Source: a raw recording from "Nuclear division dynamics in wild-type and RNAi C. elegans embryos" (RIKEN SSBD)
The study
A collection of 3D time-lapse recordings of early C. elegans embryos, either wild type (N2) or with one gene silenced by RNAi, made to measure nuclear division dynamics.

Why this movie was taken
It is one recording of many, not chosen for what it shows, and may be uneventful. The silenced gene is rpl-23 (B0336.10), by its name a large-subunit ribosomal protein gene. Imaging is label-free DIC, so there is no fluorescent marker and grey levels show optical relief, not a molecule. The six panels are focal planes of the same embryo, 3.5 µm apart, in reading order (top row left to right, then bottom row); a nucleus can pass from one panel to the next. Scale 0.158 µm per pixel. There are 168 frames, 40 s apart, from 0 to 111.3 min; time since fertilisation is not recorded and anterior is not marked. Each frame was shrunk and divided by its median brightness, so absolute brightness changes are not meaningful. 135 frames are missing and black, leaving about 33 usable; events in the gaps cannot be seen or timed exactly. No wild-type embryo is shown alongside.

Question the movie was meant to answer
When and where do nuclei divide in an early embryo with rpl-23 silenced, and does this differ from wild type?

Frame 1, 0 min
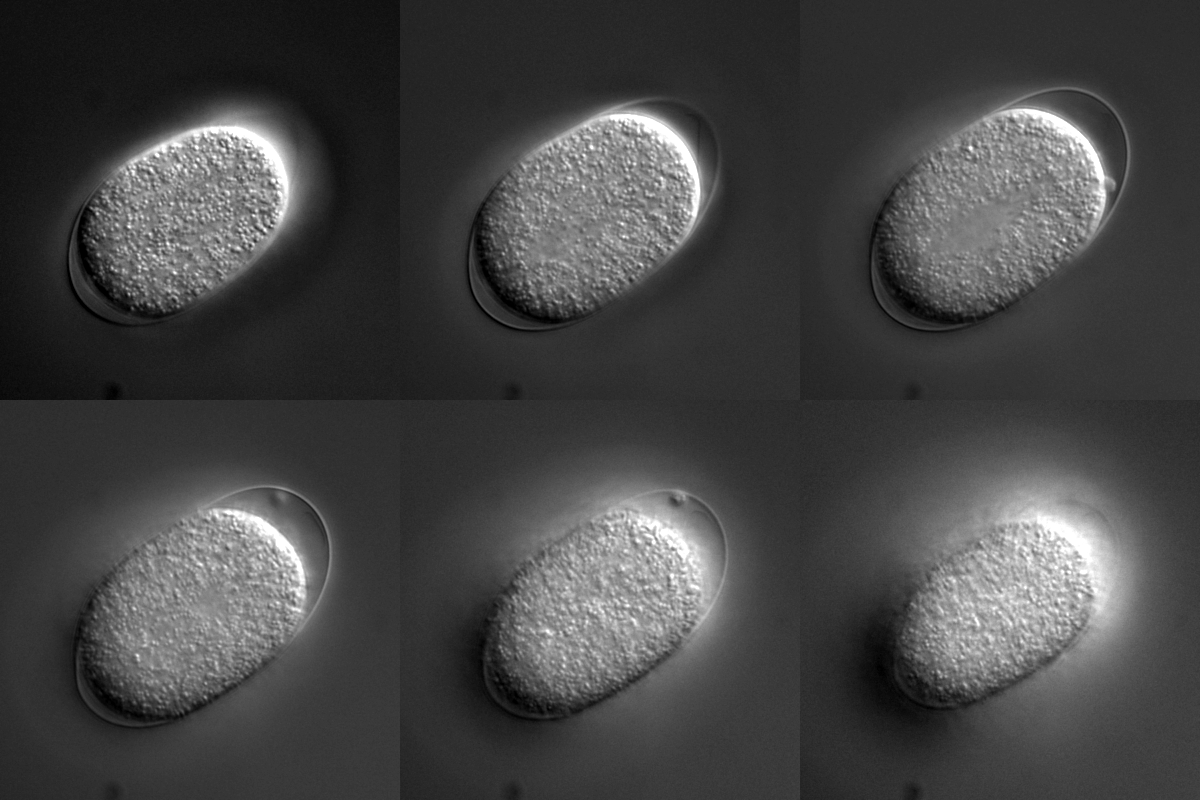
The system is a *C. elegans* embryo at the one-cell stage, enclosed in its eggshell and packed with yolk granules and other organelles. These give the coarse DIC texture, while nuclei and spindles exclude them and appear as smooth clearings. In wild-type embryos, the sperm and egg pronuclei meet, and PAR polarity proteins bias cortical pulling on the spindle toward the posterior, so the zygote divides into a larger AB and a smaller P1, which then divide at different times. These early cycles run largely on maternal products. Silencing rpl-23 should limit ribosome supply, probably already during oogenesis, so it tests whether reduced translation alters egg quality, cycle timing or division placement.

The zygote is undivided, with no furrow and no crisp round pronuclei. A granule-poor zone elongated along the long axis lies near mid-depth, clearest in the third plane, so the cell has probably entered first mitosis and built its spindle, although chromosomes cannot be resolved. Small bodies at the end with the wide gap under the shell, one on the cell surface and one near the shell, are probably polar bodies; these usually mark the anterior. The gap, about 6 µm, is not unusual: wild-type zygotes of the same collection show end gaps nearly as wide. The egg itself is small, its shell about 49 by 28 µm against 50–56 by 31–35 µm in four wild-type embryos, though one embryo cannot tie this to rpl-23.

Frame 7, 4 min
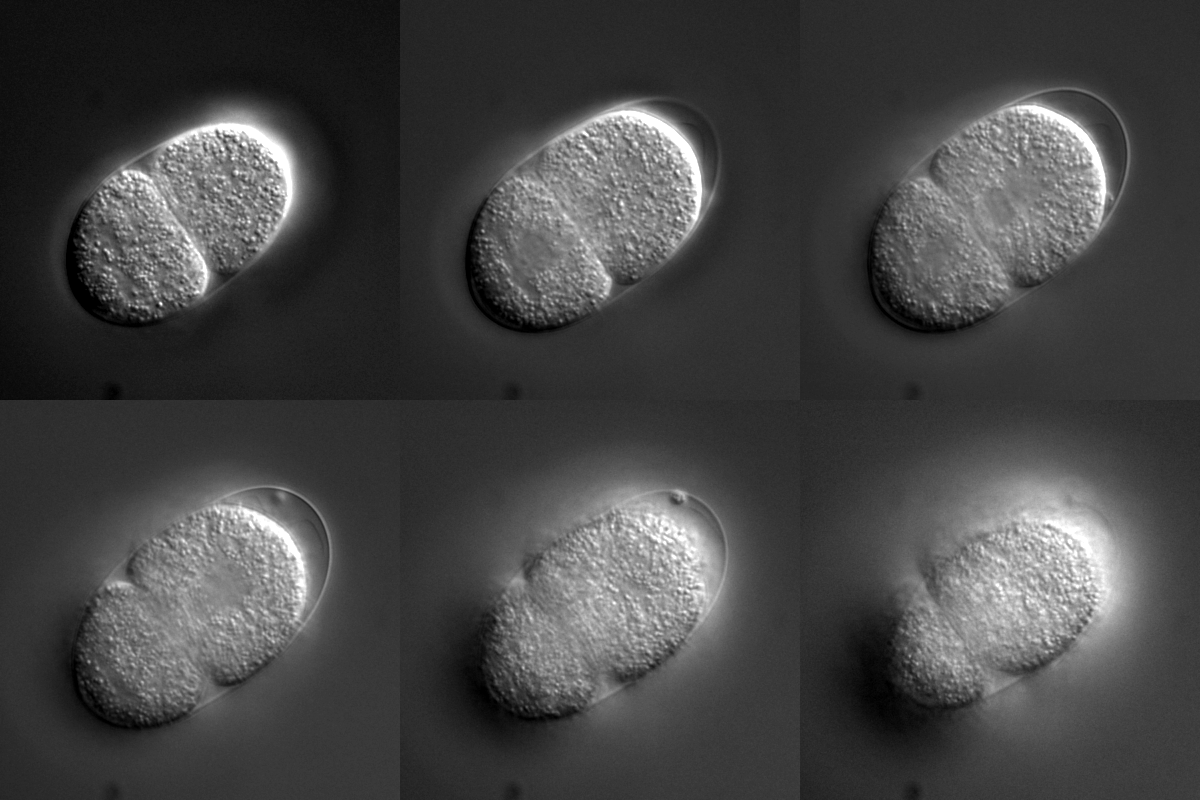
The zygote has completed its first mitosis and is finishing, or has just finished, cytokinesis, splitting into two cells across its long axis. An actomyosin ring, positioned by spindle signals, would normally drive this. The new boundary is sharp in the upper planes but hazier deeper, so complete closure cannot be confirmed throughout. The larger daughter lies at the polar-body end, supporting that end as anterior and identifying the cells as probable AB and P1. Unequal division suggests that polarity and asymmetric spindle pulling still work despite rpl-23 RNAi.

Each daughter has a granule-poor clearing, P1's mainly in the second plane and AB's in the third and fourth, near the division plane. These probably mark telophase nuclei reforming amid centrosomal microtubules, since no crisp round nuclei are visible. P1 now fills most of the former posterior gap, probably because the cell lengthened during division. Separation within 4 min fits a spindle already advanced at the start, with no obvious cytokinetic delay.

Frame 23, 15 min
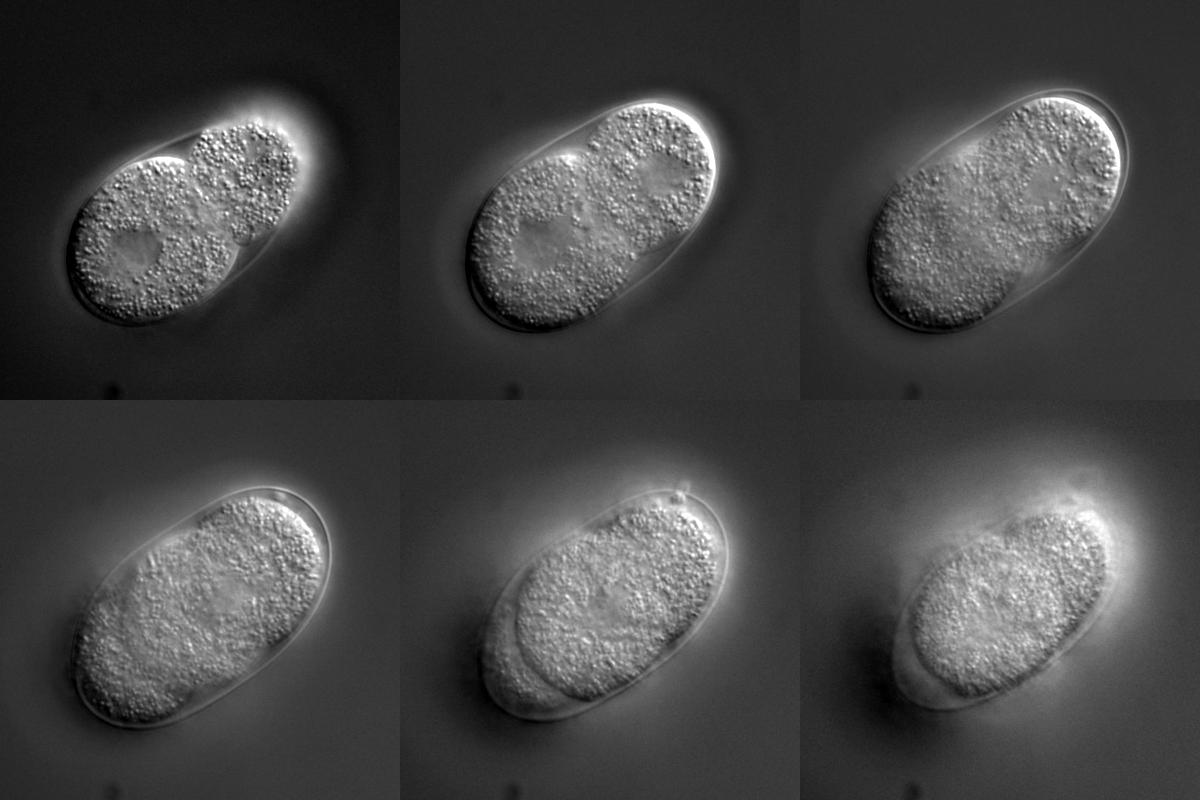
The two daughters have moved through their next cycle, and AB is probably in mitosis ahead of P1. P1 has a round, well-outlined clearing in the top plane, consistent with an intact nucleus, which widens into an irregular clearing in the second, perhaps with centrosomal cytoplasm. AB has no such outline: it has a granule-poor area near the anterior end in the second and third planes, edged by radially aligned granules like an aster, and another faint clearing deeper, in the fifth. These could be the two poles of a spindle tilted through depth. No furrow is visible in AB, though one in a steep plane could be missed.

The cells have also rearranged. P1 now dominates the top plane, while AB fills the deep planes beneath it and extends into the anterior gap, so their boundary is oblique. AB elongation within the confining shell probably drives this. AB dividing first is known from wild-type embryos, so asynchrony appears preserved; its length cannot be measured across this gap.

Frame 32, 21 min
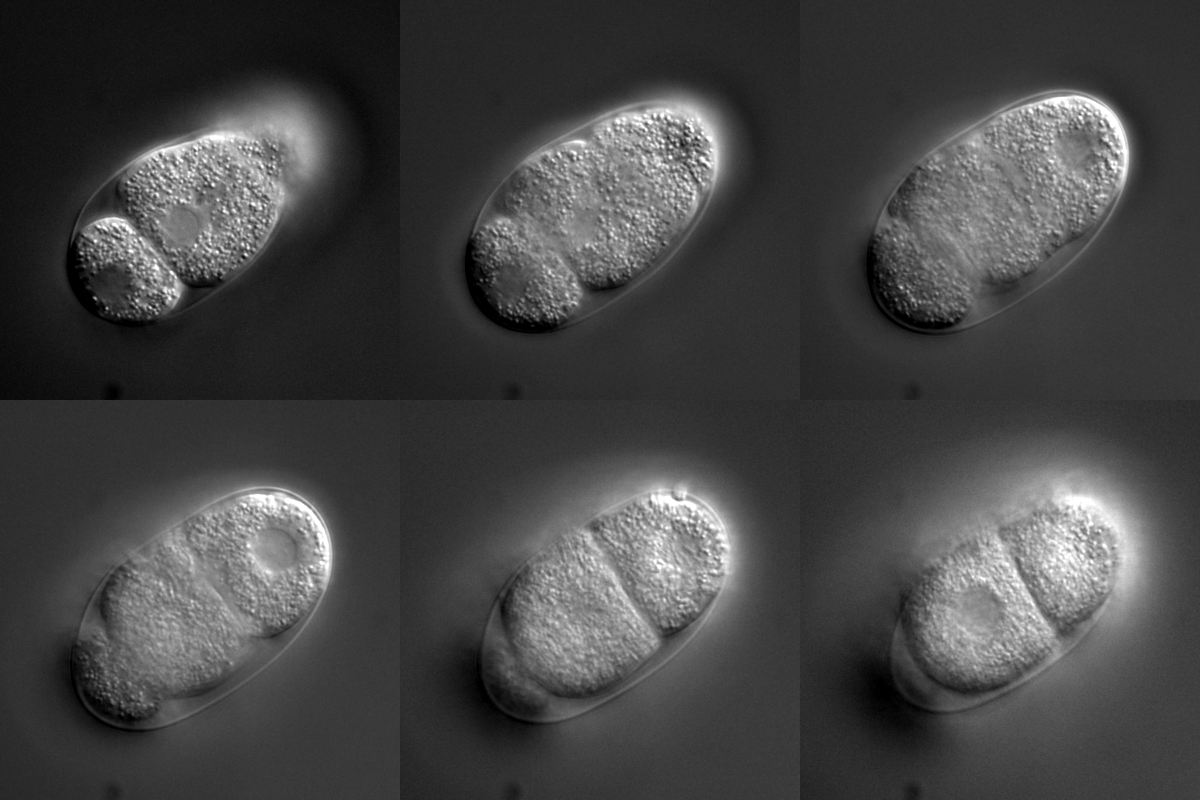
Both AB and P1 have divided within these six minutes, giving a four-cell embryo. The deep planes show two cells separated by a sharp membrane, ABa at the anterior end and ABp behind it. The upper planes show a small posterior P2 beside a much larger EMS. P1 has thus divided unequally, which suggests that PAR-dependent polarity was rebuilt in P1 and again biased its spindle despite rpl-23 RNAi.

The nuclei are reforming or already back in interphase. EMS has a crisp round nucleus close to P2, with a granule-poor patch beside it that is probably centrosomal cytoplasm. ABa's nucleus is crisp in the fourth plane and ABp's lies in the sixth, so AB's daughters separated partly through depth, supporting the tilted spindle inferred earlier. P2's clearing is less sharply edged, perhaps because its nucleus is out of focus or still reforming.

EMS above and ABp beneath suggest a normal four-cell diamond seen from the ventral side. The AB–P1 delay remains unmeasured, since both divisions fell in the gap.

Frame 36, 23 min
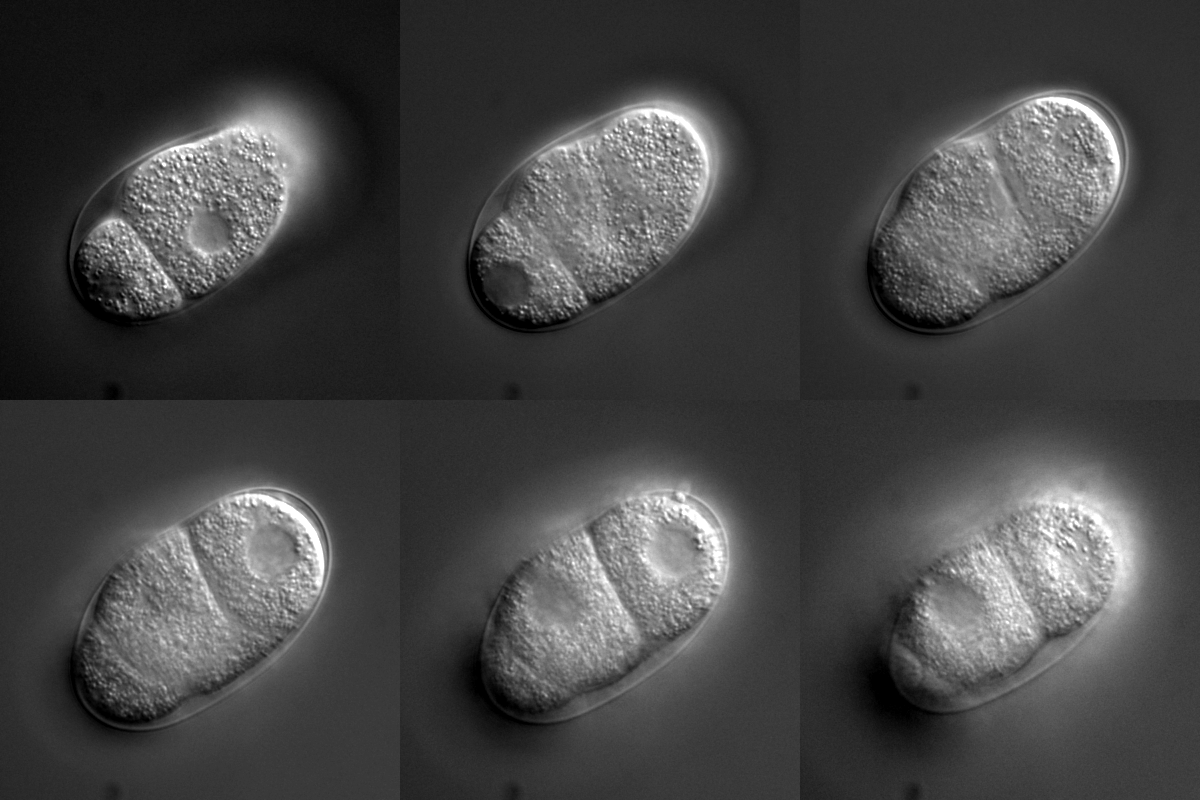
All four cells are now in interphase, with nuclei reassembled and settling into place. P2's nucleus, hazy at 21 min, has a crisp outline in the second plane near the posterior cortex, so it has either finished reforming or moved into focus. EMS's nucleus has left the P2 boundary for mid-cell, probably centred by microtubules from its centrosomes. ABa's nucleus now spans the fourth and fifth planes and ABp's the fifth and sixth. Nuclear import probably enlarges such nuclei at this stage, although some of this change may be movement through depth.

The cells are also relaxing from mitotic rounding and spreading against each other. P2 has flattened against EMS, closing one of the clefts between them, while the ABa–ABp membrane has become sharp in the third plane. Cortical relaxation and cadherin adhesion probably drive this. In wild type, P2 signals to EMS and ABp through such contacts, but signalling is invisible here. Prompt nuclear recovery gives no sign of a gross rpl-23 defect.

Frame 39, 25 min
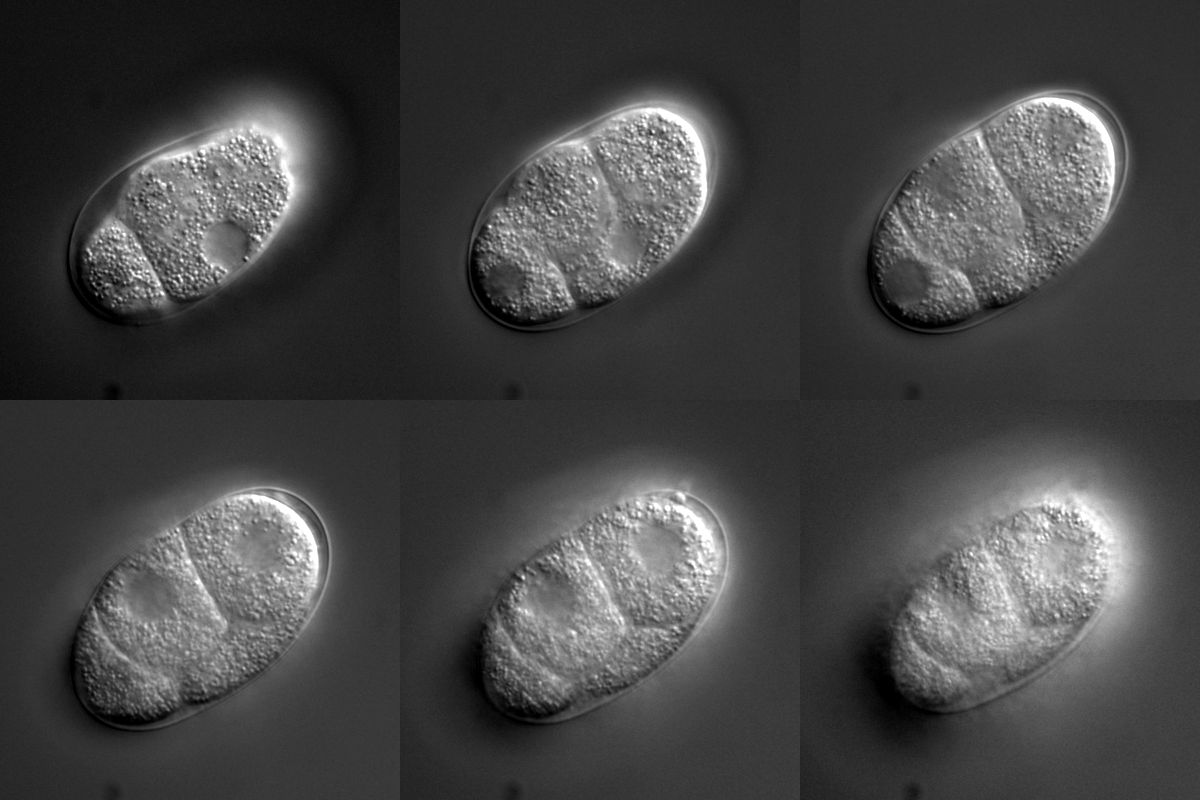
The four interphase cells are rolling together inside the eggshell, turning from the ventral view inferred earlier toward a side view. ABp rises, with its nucleus moving from the fifth and sixth planes to the fourth and fifth. P2 sinks, with its nucleus now also sharp in the third plane, and EMS slides down one flank, bringing its nucleus to the cell's edge and into the second plane. The fourth and fifth planes now cut all four cells of the diamond. The small body at the anterior shell stays put, so the cells moved within the shell rather than the whole egg turning.

Most of the shift comes late in these two minutes. As the cells round less and adhere more, uneven cortical tension and pressure against the shell or coverslip probably tip the group into a more stable packing; EMS fills the former flank gap. Wild-type embryos also commonly turn onto a side.

No cell divides. The AB daughters' nuclear outlines look softer, which could mean early prophase or simply a shift in focus.

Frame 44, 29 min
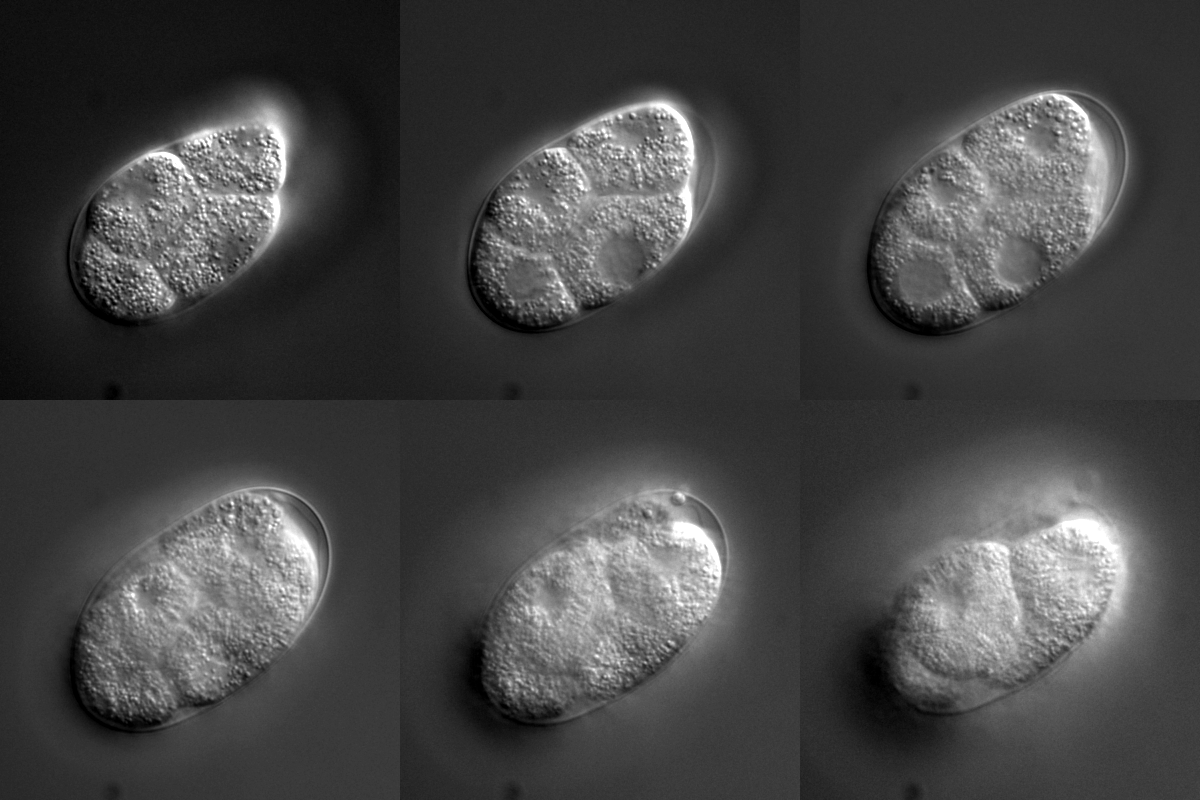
ABa and ABp have both divided within these four minutes, while EMS and P2 have not, so the embryo now has six cells. Each AB daughter split partly through depth. The upper planes show one daughter of each beside EMS and P2, and the sixth shows another pair with a sharp membrane between them. The deeper pair lies nearer EMS's side, so the spindles were probably tilted. The boundaries between upper and lower sisters are hazy at mid-depth, as expected for membranes cut obliquely, so complete closure cannot be confirmed.

The upper AB granddaughters have irregular granule-poor clearings without crisp nuclei, suggesting telophase. EMS and P2 keep large, smooth nuclei in the second and third planes, so they are still in interphase or early prophase. This supports prophase as the reason the AB nuclei softened at 25 min.

AB daughters dividing together, before EMS and P2, matches the wild-type order, so lineage-specific cell-cycle timing seems to survive rpl-23 RNAi. The wild-type left–right skew of AB sisters cannot be judged here.

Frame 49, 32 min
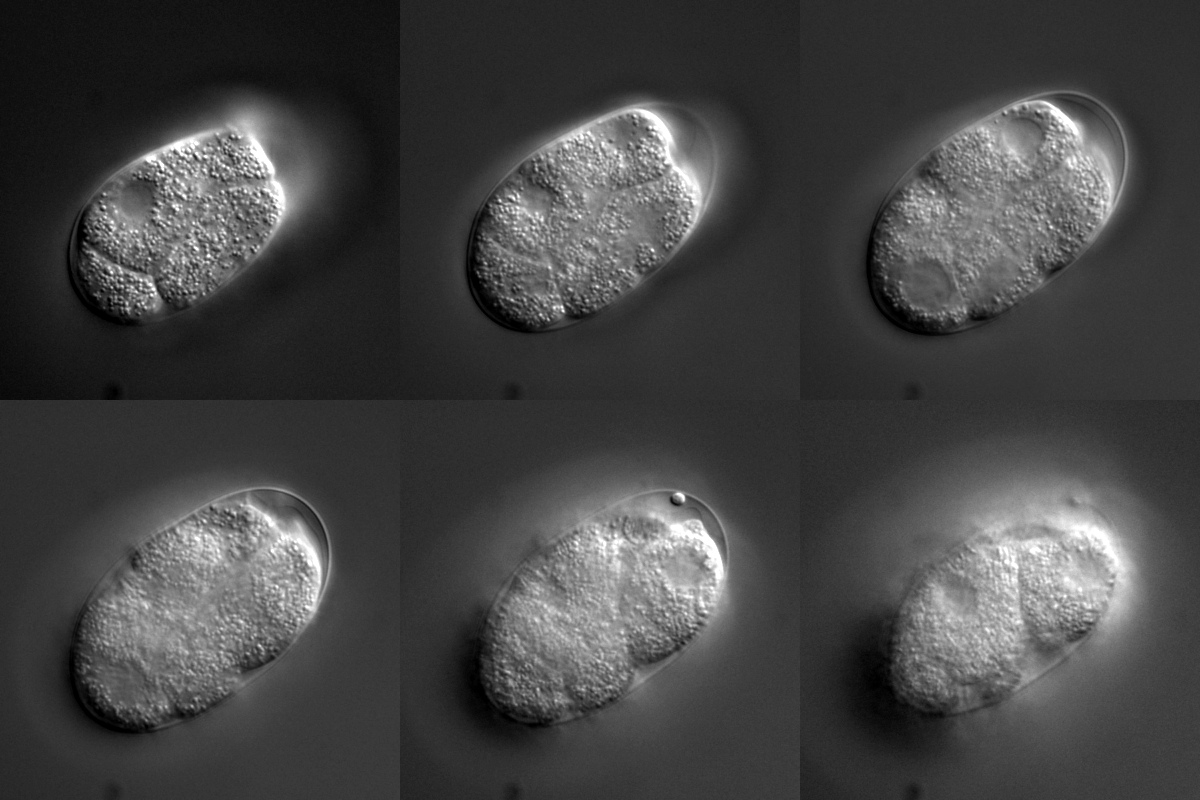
EMS has entered mitosis ahead of P2. Its large nucleus, crisp at 29 min, has lost its outline, leaving irregular granule-poor zones spread along the cell in the second and third planes, one of them near its anterior end. That suggests nuclear envelope breakdown and a spindle lying roughly anterior–posterior, although neither chromosomes nor poles are resolved. A shallow notch in EMS's outer flank could be an early furrow, but no membrane crosses the cell. In wild type, Wnt and Src signals from P2 orient this spindle, and EMS divides before P2. P2 still has a round, outlined nucleus in the third plane, so that order appears to hold despite rpl-23 RNAi.

The AB granddaughters have meanwhile returned to interphase. A crisp nucleus now sits in the upper anterior cell in the third plane, and rounded clearings mark others in the top and deep planes. The cleft between the upper two has closed as they relax and spread together. This supports the earlier telophase reading.

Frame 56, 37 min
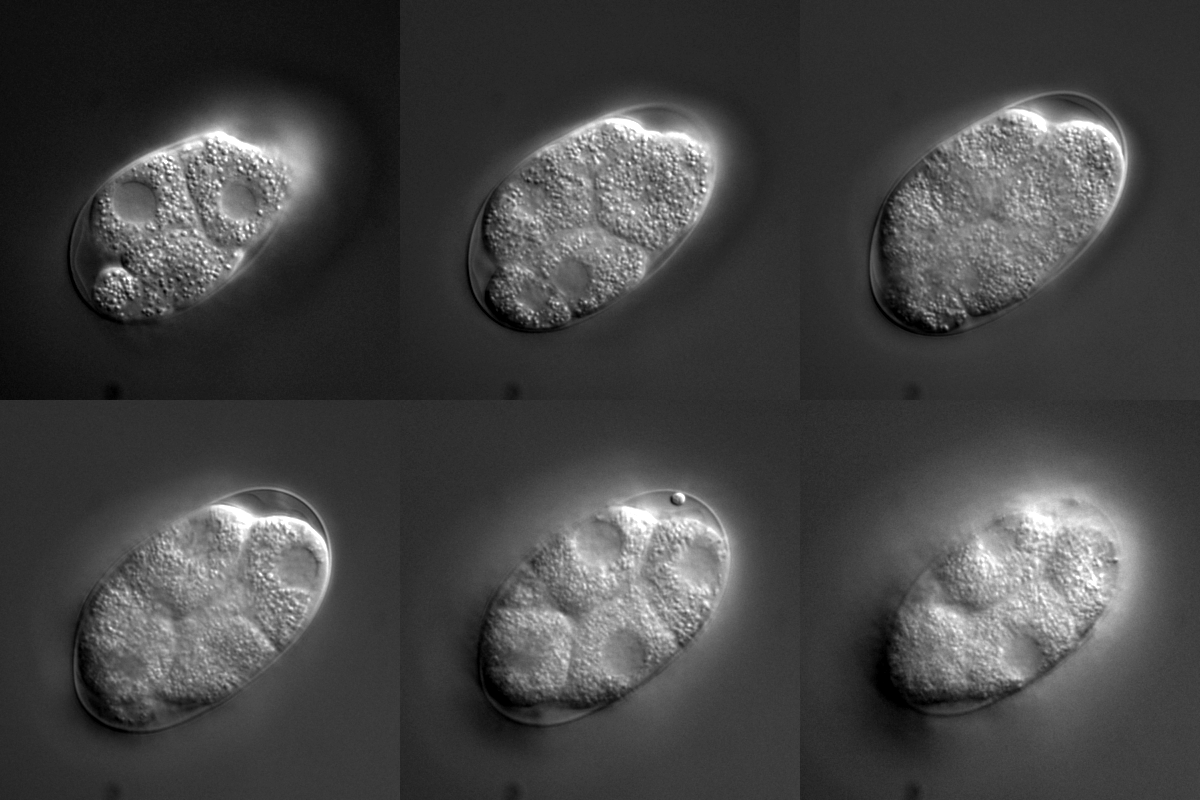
EMS and P2 have both divided within these five minutes, giving an eight-cell embryo with four cells in the upper planes and four beneath. P2's division was unequal. A small, rounded probable P3 sits at the posterior tip in the top two planes, above a larger cell, probably C, in the fourth and fifth. Biased spindle positioning in the germline lineage therefore still seems to work despite rpl-23 RNAi. EMS has split along the anterior–posterior axis, as the spread of its clearings at 32 min suggested. Its probable daughters are E, beside P3 with its nucleus in the second plane, and MS, in front of E with its nucleus in the top plane; MS fills the anterior half of EMS's former territory. They lie at nearly the same depth, so this spindle was only slightly tilted.

The gap hides which divided first, but MS's and E's nuclei are already crisp while P3's and C's are less sharply edged, which supports the EMS-before-P2 order. The AB granddaughters have not divided again: one crisp nucleus in the top plane and three among the deep cells place them in interphase. New clefts at the anterior end and around P3, together with a reopened space under the anterior shell, suggest loosened packing, probably as cells rounded and shifted during division.

